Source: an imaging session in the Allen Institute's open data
# When a drop of water ends a run, the inhibitory cells of visual cortex quieten

Twelve times in one hour, a mouse that was running and failing at its task received an unearned drop of water. Each time it stopped, and within a few seconds four fifths of the inhibitory neurons recorded in its primary visual cortex fell to a much lower level of activity. The mouse then waited, stepped forward and licked every few seconds, and eventually ran again. On the screen, the same flashing stripes carried on throughout.

The inhibitory network's activity is set more by the animal's state than by the stimulus. The start of a movement and a long run favour different cells. A repeated image drives the network more steadily and strongly in the running mouse, while a new image drives it well in either state. And although the mouse scored poorly, both its cortex and its legs registered the changes it was supposed to report.

## The cells and the task

Inhibitory neurons are a varied minority of cortical cells. From other work, parvalbumin (PV) cells mainly inhibit the cell bodies of excitatory neurons, and somatostatin (SST) cells their dendrites. VIP cells mainly inhibit other inhibitory cells. Layer 1, just under the surface, has its own types, many in the Lamp5 family.

In this six-month-old female mouse, inhibitory cells of all classes were targeted with the fast calcium indicator jGCaMP8s. The recording followed 767 of them in a column 400 µm wide, at eight depths from 39 to 261 µm, spanning layer 1 and layer 2/3. The classes cannot be told apart here. Activity is given as percent change from each cell's baseline fluorescence (ΔF/F), and differences as percentage points.

The mouse, head-fixed on a running wheel, was at an early stage of learning to detect change. A grating appeared for 250 ms every 750 ms, and now and then turned by 90 degrees. A lick within about 0.75 s of the turn earned water, while a premature lick held off the next turn for at least three seconds. Five free drops opened the session, and another came with the next change after every ten misses in a row. Of 280 changes, 42 earned water, 24 came with free water and 214 were missed. The logged stimulus times ran one second late; true times are used here.

## Free water ends the run and quietens the network

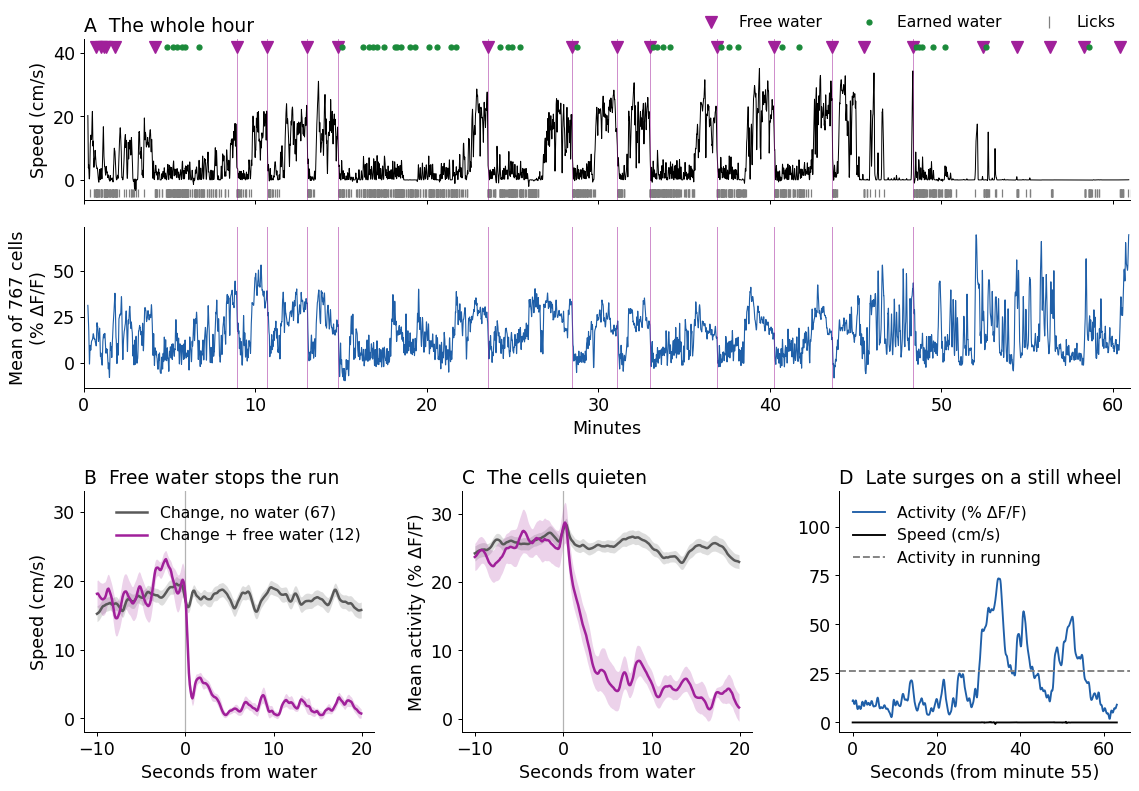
For 45 minutes the mouse alternated between two ways of behaving. It ran, and never licked in time, or it waited and licked often. Running produced misses, misses produced a free drop, and the drop restored waiting. Ten of the twelve runs lasting over 30 s ended this way.

Across the twelve scheduled drops that arrived during running, speed fell from 19 to under 2 cm/s. The mouse halted within about half a second, well before its first lick at a median of 1.5 s, so it probably heard or felt the delivery. Mean inhibitory activity fell from 25% beforehand to 4.5% in the period 5 to 20 s afterwards, passing halfway at 2 s. It fell on all twelve occasions. After 67 changes without water during similar running, it fell by only one point. Running resumed a median of 50 s after the last drop, whether free or earned.

Of the 767 cells, 616 (80%) fell reliably and 17 rose. The fall was about twice as large above 200 µm (23 to 25 points) as below it (11 points).

Most of the fall probably reflects the change of state, though stopping and drinking came together. Earned drops, which came when activity was already low, left the level unchanged (9.8% before, 9.4% after). Six late free drops given to a stationary mouse were followed by three falls and three rises. Water may still add a dip: 2 to 5 s after a rewarded lick activity stood at 6%, against 9% after a lick that came too late, at similar wheel speed. Reward is known to excite VIP cells across the cortex (Szadai et al., 2022), yet no cell here showed a reliable extra burst in the first second after a free drop interrupted a run. The simultaneous stop could have hidden one.

Running is known to raise the activity of VIP, SST and PV cells alike during visual stimulation (Pakan et al., 2016), and acetylcholine fibres in cortex stay active through a run (Reimer et al., 2016). The likely mechanism is withdrawal of that sustained drive and of some local excitation. This need not mean that excitatory cells were released, since their own input probably fell too.

## Late in the hour, the network surges without running

In the last 15 minutes the mouse ran only 6% of the time, against 42% earlier. Yet the network produced 58 surges, typically 3 s wide and 12 s apart. In 23 of them the wheel moved less than a centimetre and there was no lick within three seconds either side. These still surges recruited 90% of the cells and peaked at a median of 39%, close to the peaks within earlier runs (36%; running averaged 26%).

Wheel speed predicted 42% of the variance in mean activity during the first 45 minutes and none in the last 15, although the few late runs still lifted activity to about 40%. The surges resembled running: cells that rose most in a run also rose most in a surge, with a correlation across cells of 0.62. The focal planes shifted by less than 1 µm over the session, so slow drift is not the cause.

Locomotion is therefore unnecessary for the high state, but the mouse was seldom entirely motionless in it. Tiny wheel twitches accompanied 20 of the 23 still surges, against 7% of comparable quiet moments. A reasonable guess is that the surges are brief arousals, with fidgeting, in a tiring or sated mouse. Other work links rapid pupil dilations to bursts in noradrenaline fibres (Reimer et al., 2016), but pupil and face measurements were not available here.

## Starting to move and keeping going favour different cells

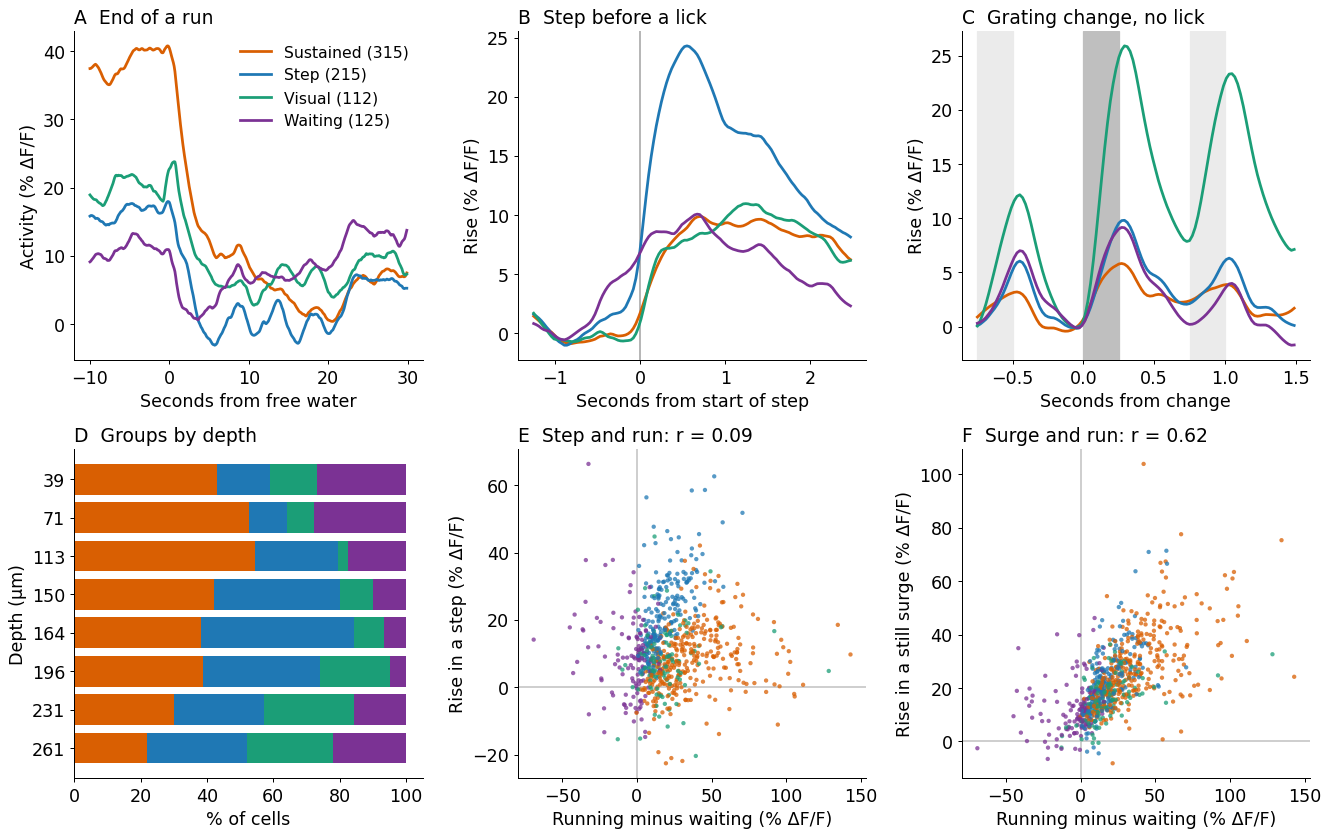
The waiting mouse had a habit. About every five seconds it pushed the wheel forward some 7 cm, and half a second after starting it licked. Such a step preceded 85% of the lick bouts that began from rest, and steps excited 79% of the cells.

A cell's response to a step said almost nothing about its response to sustained running (correlation 0.09), although each measure repeated well across halves of the data (0.93 and 0.96). Steps without a lick recruited nearly the same cells as steps with one (0.87), so the tongue is not the explanation. Nor is the glow of surrounding fibres, which responded to steps and runs with almost the same spatial pattern (0.89).

The difference lies largely in how long the movement lasts. In 23 runs begun from a standstill, the first second recruited much the same cells as a step (0.73). After 4 to 8 s that likeness had faded (0.17), and the pattern of sustained running had taken over (0.74). Slow build-up of calcium in some cells probably adds to the split, since steps and runs were somewhat more alike in estimated firing (0.36).

One fluctuation shared across the population accounted for a third of the variance. Around it, the cells formed a continuum that can be divided into four groups with somewhat arbitrary borders. Across interleaved halves of the session 89% of cells fell into the same group, and across its first and second half hours 75%, against 29% by chance.

Sustained cells (41%) rose 38 points from rest in running but only 8 in a step, and responded weakly to gratings. They made up over half the cells at 71 and 113 µm, and 22% at 261 µm.

Step cells (28%) rose 21 points in one step, as much as in full running (20 points). They were commonest at 164 µm, where they were 46% of cells.

Visual cells (15%) rose 8.5 points to a repeated grating and 21 to a changed one. They made up 27% of the two deepest planes and only 3% at 113 µm.

Waiting cells (16%) were on average 5 points less active in running than in waiting, though they too dipped briefly after free water. For many, the preference depends on how background glow is discounted. Twenty-eight were dimmer during running even with that glow included, and 21 of those lay in the top two planes, in or near layer 1.

The groups were intermingled sideways. Cells less than 50 µm apart laterally were hardly more correlated than cells over 300 µm apart (0.29 and 0.28). That suggests that cell type and depth determine which widespread inputs a cell follows. Molecular identity is known to predict state dependence: VIP and most Lamp5 cells favour running, while one Lamp5 subtype favours quiet states (Bugeon et al., 2022). As guesses, the sustained group is rich in VIP and Lamp5 cells, the step group in PV cells following a burst of local excitation, and the deep visual group in SST cells.

## Running boosts the repeated grating more than the new one

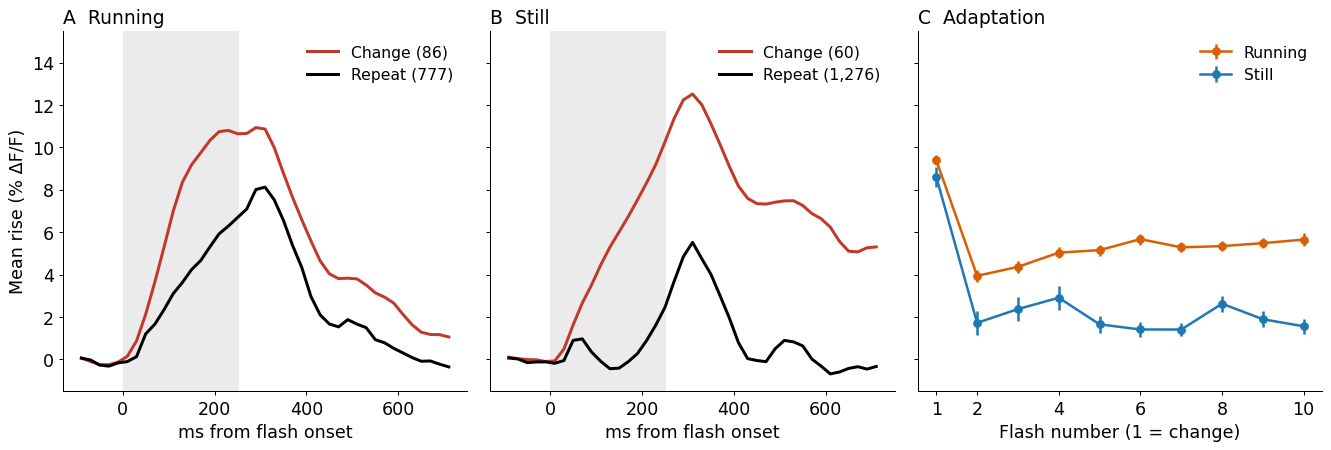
Repeated gratings excited 78% of the cells and suppressed 8%. Half the cells (49%) responded more to a grating when it was new than when the same grating was repeated, and only 2% responded less. The background glow also follows the flashes, and discounting it in full leaves 57% excited and 33% preferring the new grating.

The size of that preference depended on state. Measured 100 to 350 ms after onset, a repeat raised mean activity by 5.6 points in the running mouse and 1.9 in the still mouse. The gap was widest while the grating was on, and the later peaks were closer, at 8 and 5.5 points. A change raised activity by 9.4 and 8.6 points, which were not reliably different, although the response rose faster during running. Over that window a change was thus worth 1.7 repeats in running and 4.5 in stillness. No licks accompanied these flashes. Most of the still changes came late in the hour, but the contrast held within that period alone (8.7 against 2.3 points).

When the mouse was still, visual cells kept two thirds of their response to repeats, step cells kept a quarter, and sustained cells almost none. Orientation could be read from the population's response to a single repeat 91% of the time in running and 77% in stillness.

Adaptation was fast. In both states the mean response had dropped by the second flash and declined no further, although that flash rides on the tail of the first and is probably underestimated. Nothing comparable accumulated over the hour. During running, the response to repeats stayed between 5.1 and 5.9 points in every ten-minute block.

Running does not simply multiply visual responses in these cells. It seems to counteract the loss of response to a repeated image. A plausible mechanism is that repetition weakens the excitatory input for one orientation, leaving it too weak to fire many inhibitory cells unless they are already depolarised. Fresh input succeeds either way. A ceiling on the change response would give a similar result. High background activity alone was not enough, because during late periods of high activity on a still wheel, repeats evoked just 2.7 points.

## In the still mouse, a repeated flash evokes three beats

State changed the shape of the response as well as its size. In both states, activity began to rise 40 to 60 ms after the grating appeared. During running it kept climbing for the whole flash. In the still mouse it reached a one-point peak at about 60 ms and was back at or below baseline by 130 ms, with the grating still on the screen. A much larger peak followed at 310 ms, after the grating had gone, and a small third one at 510 ms. Both later beats also appeared in running, so the early pause is what marks stillness.

The network therefore gives its largest response to a repeated image just after the image ends. Disappearance of the grating probably contributes, but the second rise began before 250 ms, so that cannot be the whole cause. The early pause was clear above 200 µm, whereas deeper cells stayed above baseline. A changed grating filled it in.

Peaks 200 to 250 ms apart correspond to 4 to 5 cycles per second. Familiar stimuli are known to evoke a rhythm near 5 Hz in mouse visual cortex (Gao et al., 2021). These beats may be a damped form of it, in which excitation, a pause and a rebound pass around the loop between thalamus and cortex. But the first two peaks lie one flash duration apart, so this session cannot separate such a rhythm from onset and offset responses followed by a single rebound.

## The change is seen, but the lick comes late or not at all

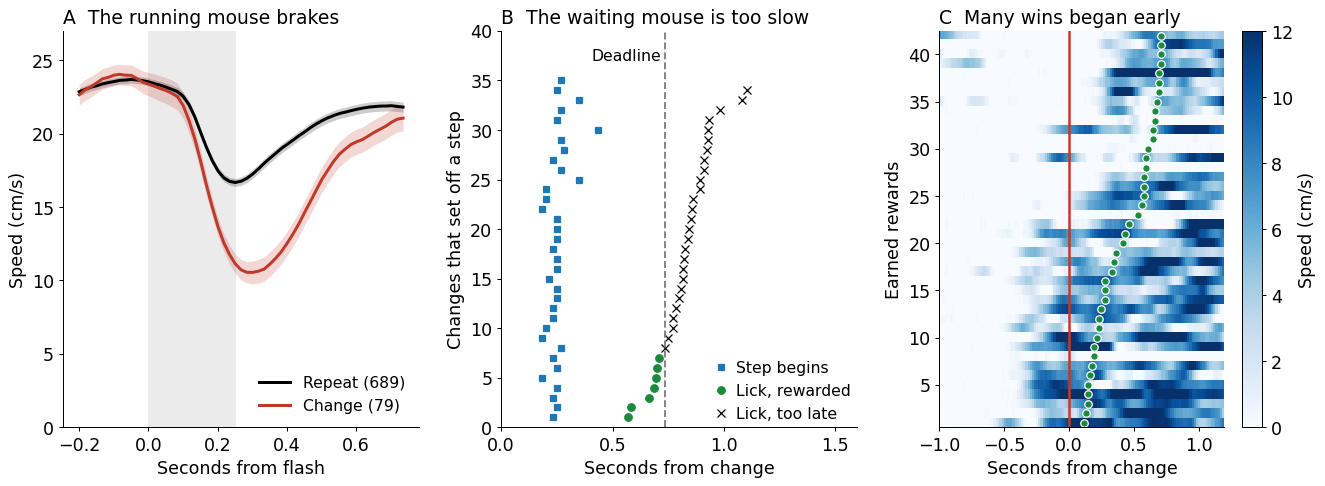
The mouse earned water on only 16% of the changes that offered no free drop. Yet the inhibitory population signalled the changes clearly. On flashes with no lick, its activity ranked a change above a repeat 99% of the time in running and 98% in stillness, in trials not used to build the readout.

The mouse's legs registered the change as well. While running, it braked about 0.1 s after a flash appeared, losing on average 25% of its speed for a repeat and 52% for a change. Yet it licked in time for none of the 86 changes it met at speed without free water. Braking did not create the cells' response, which was the same on repeats with weak and strong braking (5.8 and 5.7 points). Braking to repeats also faded, from 37% in the first quarter hour to 21% later, while the cells' response held steady.

While waiting at rest, the mouse stepped after 35 of 53 changes (66%), compared with 18% of repeats at a similar time since its last lick. The step began promptly, at a median of 0.25 s. A lick followed in 34 cases, but at a median of 0.82 s, just past the deadline. Only seven were rewarded. Conversely, in 24 of the 42 earned rewards the wheel was already turning before the change appeared, so many successes probably began as guesses.

For changes met at rest, with or without a step, the cells' early response was the same on 12 hits and 46 misses (5.6 and 5.7 points). The limit on performance seems to lie beyond these cells. Late licks, typically delayed by half a second of stepping, made up a quarter of the misses (53 of 214). Another 91 misses came during running, and most of the rest in the last quarter hour, when the mouse had largely stopped responding. The session does not show that the mouse uses this cortical signal, and the braking could arise in the midbrain.

## The network stirs half a second before a step

Before steps made away from any change, waiting cells climbed most visibly. They were 4.8 points up in the period 0.35 to 0.1 s before movement, over and above their usual response to the flashes. Step cells had risen 1.9 points by then, and sustained and visual cells not at all.

The groups were already drifting in different directions, however. Over the same interval in equally long waits with no step, waiting cells crept up by about one point while the other three groups sank by 2 to 3. Against that background all four groups gained 2 to 4 points before a step, starting about half a second before the wheel turned, and the surrounding glow rose with them. This shared rise may reflect preparation, arousal or a shift of posture that the wheel does not register.

It gave little warning. Activity in the four groups before a flash distinguished flashes followed by a step from the rest with a score of 0.56, where 0.5 is chance and 1 is perfect. Time since the last movement and lick did equally well, and the two together reached 0.61. Even just before movement, each group's extra rise scored only about 0.65.

What sets waiting cells apart is their slow climb through a wait. If they inhibit the dendrites in layer 1, as many of their neighbours are known to do, that inhibition would build during each wait and ease during a run. This remains a guess, resting on one hour in one mouse with no record of the excitatory cells.

